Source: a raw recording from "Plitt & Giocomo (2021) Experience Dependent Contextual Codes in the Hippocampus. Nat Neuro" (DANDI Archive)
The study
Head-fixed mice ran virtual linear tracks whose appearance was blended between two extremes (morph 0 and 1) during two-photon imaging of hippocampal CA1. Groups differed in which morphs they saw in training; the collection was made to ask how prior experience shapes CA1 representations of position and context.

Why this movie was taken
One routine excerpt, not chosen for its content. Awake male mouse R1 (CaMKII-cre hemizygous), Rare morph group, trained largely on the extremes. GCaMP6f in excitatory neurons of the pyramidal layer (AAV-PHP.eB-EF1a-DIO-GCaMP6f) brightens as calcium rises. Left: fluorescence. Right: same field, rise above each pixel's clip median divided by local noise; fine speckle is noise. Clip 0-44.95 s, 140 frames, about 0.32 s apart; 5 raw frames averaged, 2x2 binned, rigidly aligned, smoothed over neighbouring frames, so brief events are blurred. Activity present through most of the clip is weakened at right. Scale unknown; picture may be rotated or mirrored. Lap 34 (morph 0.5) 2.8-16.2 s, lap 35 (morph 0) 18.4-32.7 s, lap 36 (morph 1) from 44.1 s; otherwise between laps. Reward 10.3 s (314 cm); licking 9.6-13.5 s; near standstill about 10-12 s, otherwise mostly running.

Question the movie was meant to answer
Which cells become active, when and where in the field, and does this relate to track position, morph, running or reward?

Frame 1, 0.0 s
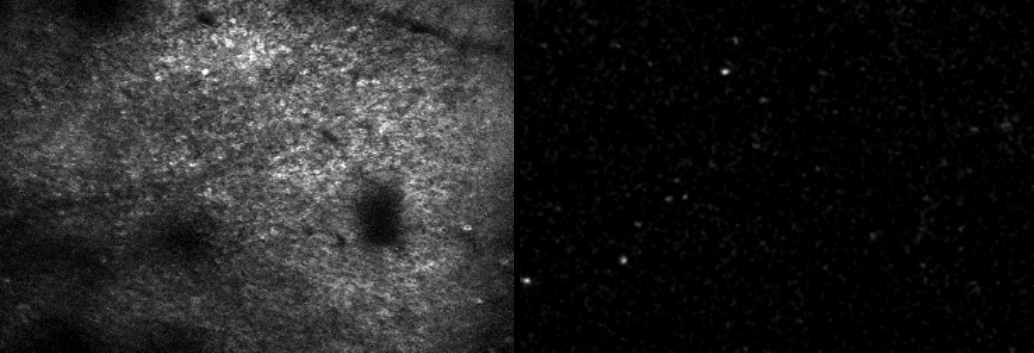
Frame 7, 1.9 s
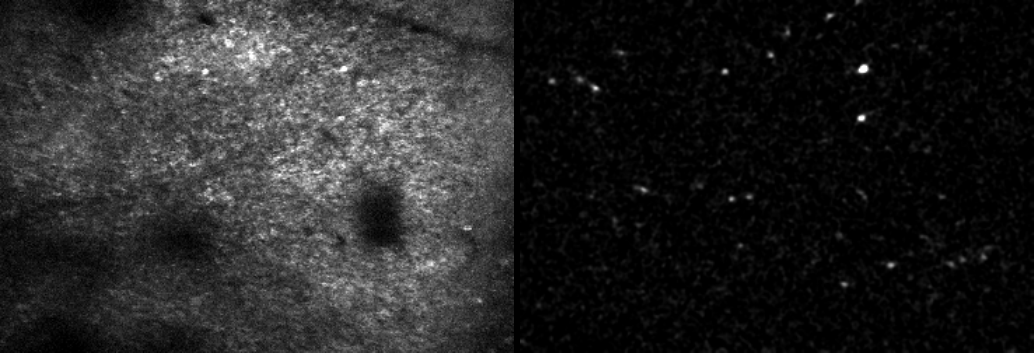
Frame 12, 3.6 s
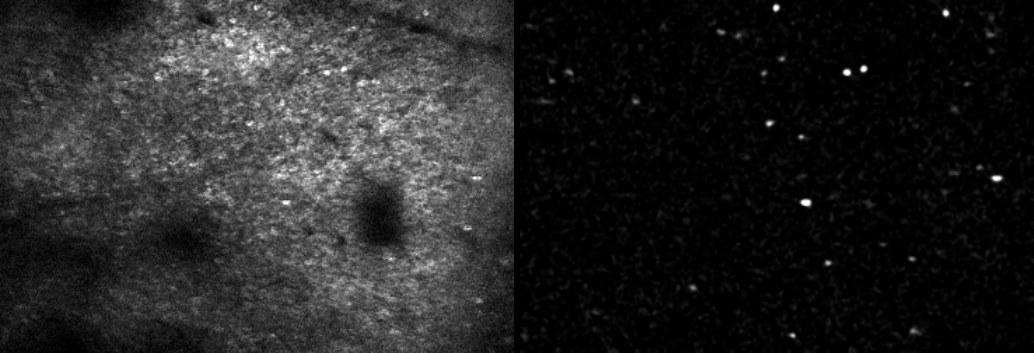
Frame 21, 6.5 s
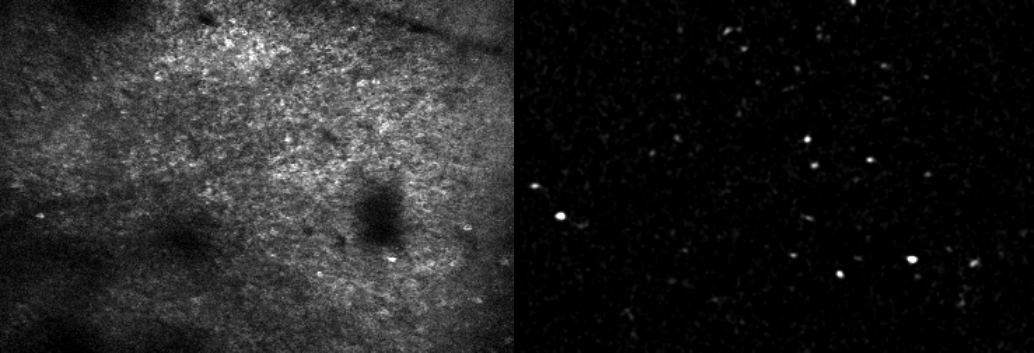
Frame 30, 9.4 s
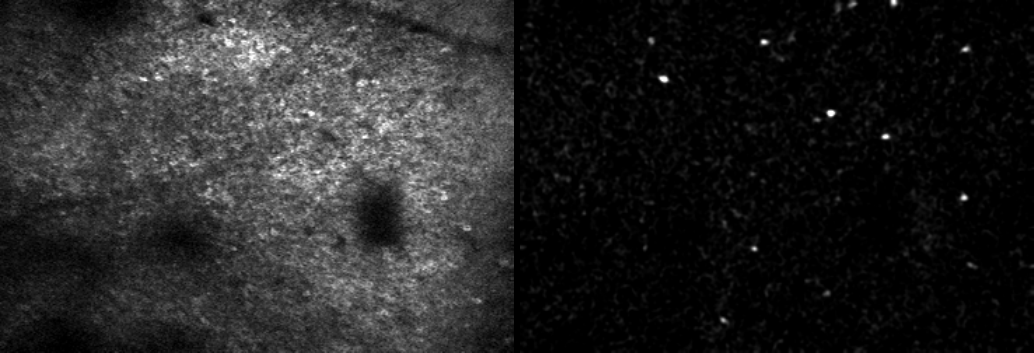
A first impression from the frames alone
Gap length or previous outcome, rather than morph, could select the starting ensemble. Seen and given: laps 34 and 36 share starters and both follow longer gaps (at least 2.8 s, and 11.4 s). Lap 35, with the odd starting set, follows a 2.2 s gap after a rewarded lap. The recurring off-track cell fired in both longer gaps and not in the short one. Inference: CA1 may enter the track in a state set by the timeout or the last reward outcome, and morph is confounded with this in the clip. The notes did not consider this rival. The outcome of the lap before 34 is unknown, and its gap may be only slightly longer than 2.2 s.

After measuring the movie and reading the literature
Track appearance, not waiting time, sorts starting cells
Two virtual-track laps start with the same CA1 cells and a third with a different set; in one other session listed for the same mouse, three laps matched for waiting time and previous reward still sort by track appearance, so those factors are not needed, but whether they bias ambiguous tracks is untested.

The decisive comparison, the same track after different waits or outcomes, does not occur in any of the six clips. What follows is a narrower test.

The first reader saw laps 34 (morph 0.5) and 36 (morph 1) begin with the same cells while lap 35 (morph 0) does not, and worried that the wait or last reward, rather than the track, explains it. The pattern is real. Laps 34 and 36 share 11 spots where 0.7 are expected and correlate 0.58; 34/35 and 35/36 are near zero. It is visible directly and is not movement. The confound is partly real: lap 35 follows reward and 2.2 s, lap 36 no reward and 11.4 s. The wait before lap 34 is only "at least 2.8 s".

In another session listed for the same mouse, laps 55, 56 and 57 have equal waits and all follow reward. The one same-track pair correlates 0.71; the two different-track pairs 0.13 and 0.26. Lap 56 is telling. During the preceding gap its ensemble resembles laps 54 and 55 (0.56, 0.47) more than lap 57 (0.30); on the track it resembles lap 57. In the main clip laps 34 and 36 share no spots before onset and 11 after. The gap's ensemble therefore does not dictate the track's. Laps 34 and 35 also differ in all nine position bins, as expected of different maps.

Not everything agrees. Different-track pairs in that session still exceed the null (0.13-0.29 against 0.06), and very early some share nearly as many spots as like pairs (8 against 9). Like laps can be alike before onset (0.82). In mouse F5, neighbouring morphs 0.25 and 0 do not match (-0.05) while more distant ones do weakly (0.26). In F1 a lap after a timeout shares nothing with two earlier laps, but its morph changed. Gap activity may keep a trace of the track just left, in two sessions with one informative gap each.

Averaging, smoothing and alignment blur timing by a few tenths of a second and could smear activity across lap onset. They cannot readily make the same spots recur 41 s apart and skip lap 35 (inference). Per-clip baselines hide lasting activity. Excerpting hides lap 33 and cuts lap 36, and so makes the confound unresolvable here. Spots are not verified neurons.

Context-dependent CA1 maps in morphed environments are known (PMC9065029); block-wise reward expectation can reshape maps (PMC9636178). The source text could not be opened. Seen: sorting by track in one matched set of three laps. Untested: cause, and any history bias on ambiguous tracks. The finding is ordinary, and the wait hypothesis is unnecessary rather than excluded.

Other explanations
1. Gap or outcome alone selects the starters: about 8%. FOR: confounded with morph in the main clip if lap 34 followed a timeout; 0.0 s resembles 41.4 s (0.40), both 2.7-2.8 s before onset, though the averaged value of 0.33 falls to 0.11 without three spots. F1 lap 91, after 11.2 s and a miss, shares 0 of 9 active spots with 89 and 0 with 90 (expected 0.7, 0.5), but morph also changed. AGAINST: laps 55-57 in R1, and no shared pre-onset ensemble for 34/36.
2. History biases how ambiguous tracks are read while morph still matters: about 15%, inside the 80%. Untested.
3. The track just left shapes the gap ensemble (not the starters). Gaps after high or middle morphs resemble each other more than the one gap after morph 0: R1 0.47-0.82 v 0.06-0.30; R3 0.78-0.80 v 0.49-0.57. Seen in 2 sessions with one morph 0 gap each, which is always the last gap in the clip, so order is confounded; in the main, F5, F1 and R3-499 clips all pre-onset pairs are near zero (-0.08 to 0.10).
4. Running speed, licking or another unmatched difference: about 8%. Not modelled.
5. Drift, focus or time order: about 4% together; lap 36 returns to the set of lap 34, skipping 35, with at most 0.1 px shift.

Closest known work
Nearest opened: PMC9065029 (passages), CA1 imaging across morphed environments with partly correlated maps and an attractor-like population response. Same: intermediate environments, context recall. Differs: freely moving, one environment recorded per day, no lap-wise gaps. Left as new after it: nothing established; only the untested history bias and the small gap-ensemble lead (rival 3).
PMC9636178 (opened passages): lowered reward expectation restructures CA1 maps throughout the track. Differs: blocks of laps in one unchanging track, not one previous lap or a timeout.
PMC8893323 (source): not openable.
PMC10120768, PMC13092332 (abstracts only): global remapping in CA1 and retrosplenial cortex between virtual tracks.

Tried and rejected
My first null included windows overlapping other lap onsets (maxima up to 0.78); replaced by a null clear of all onsets (max 0.01-0.25). I first took pre-onset activity as common to all laps in R1; it is not: pairs range 0.06-0.82. To exclude decaying fluorescence I scored newly rising activity only: main 34/36 0.42, R1 56/57 0.61 against 0.16 and 0.26 for 55/56 and 55/57, whose intervals reach zero; R3 30/31 falls from 0.52 to -0.02 in its short window. Whole-lap convergence of 34/35: none. Gap 1/gap 3 spot overlap: chance. R3-499 107/108 (morphs 1 and 0.5; gaps at least 2.8 and 2.2 s): 0.33, with 3 shared spots and the first gap unknown. R3-494 lap 31 (0.25) is closer to 0.5 (0.68-0.69) than to 0 (0.52), in 0.6 s. Ten searches returned no paper, by title or opening, testing gap length as the selector.

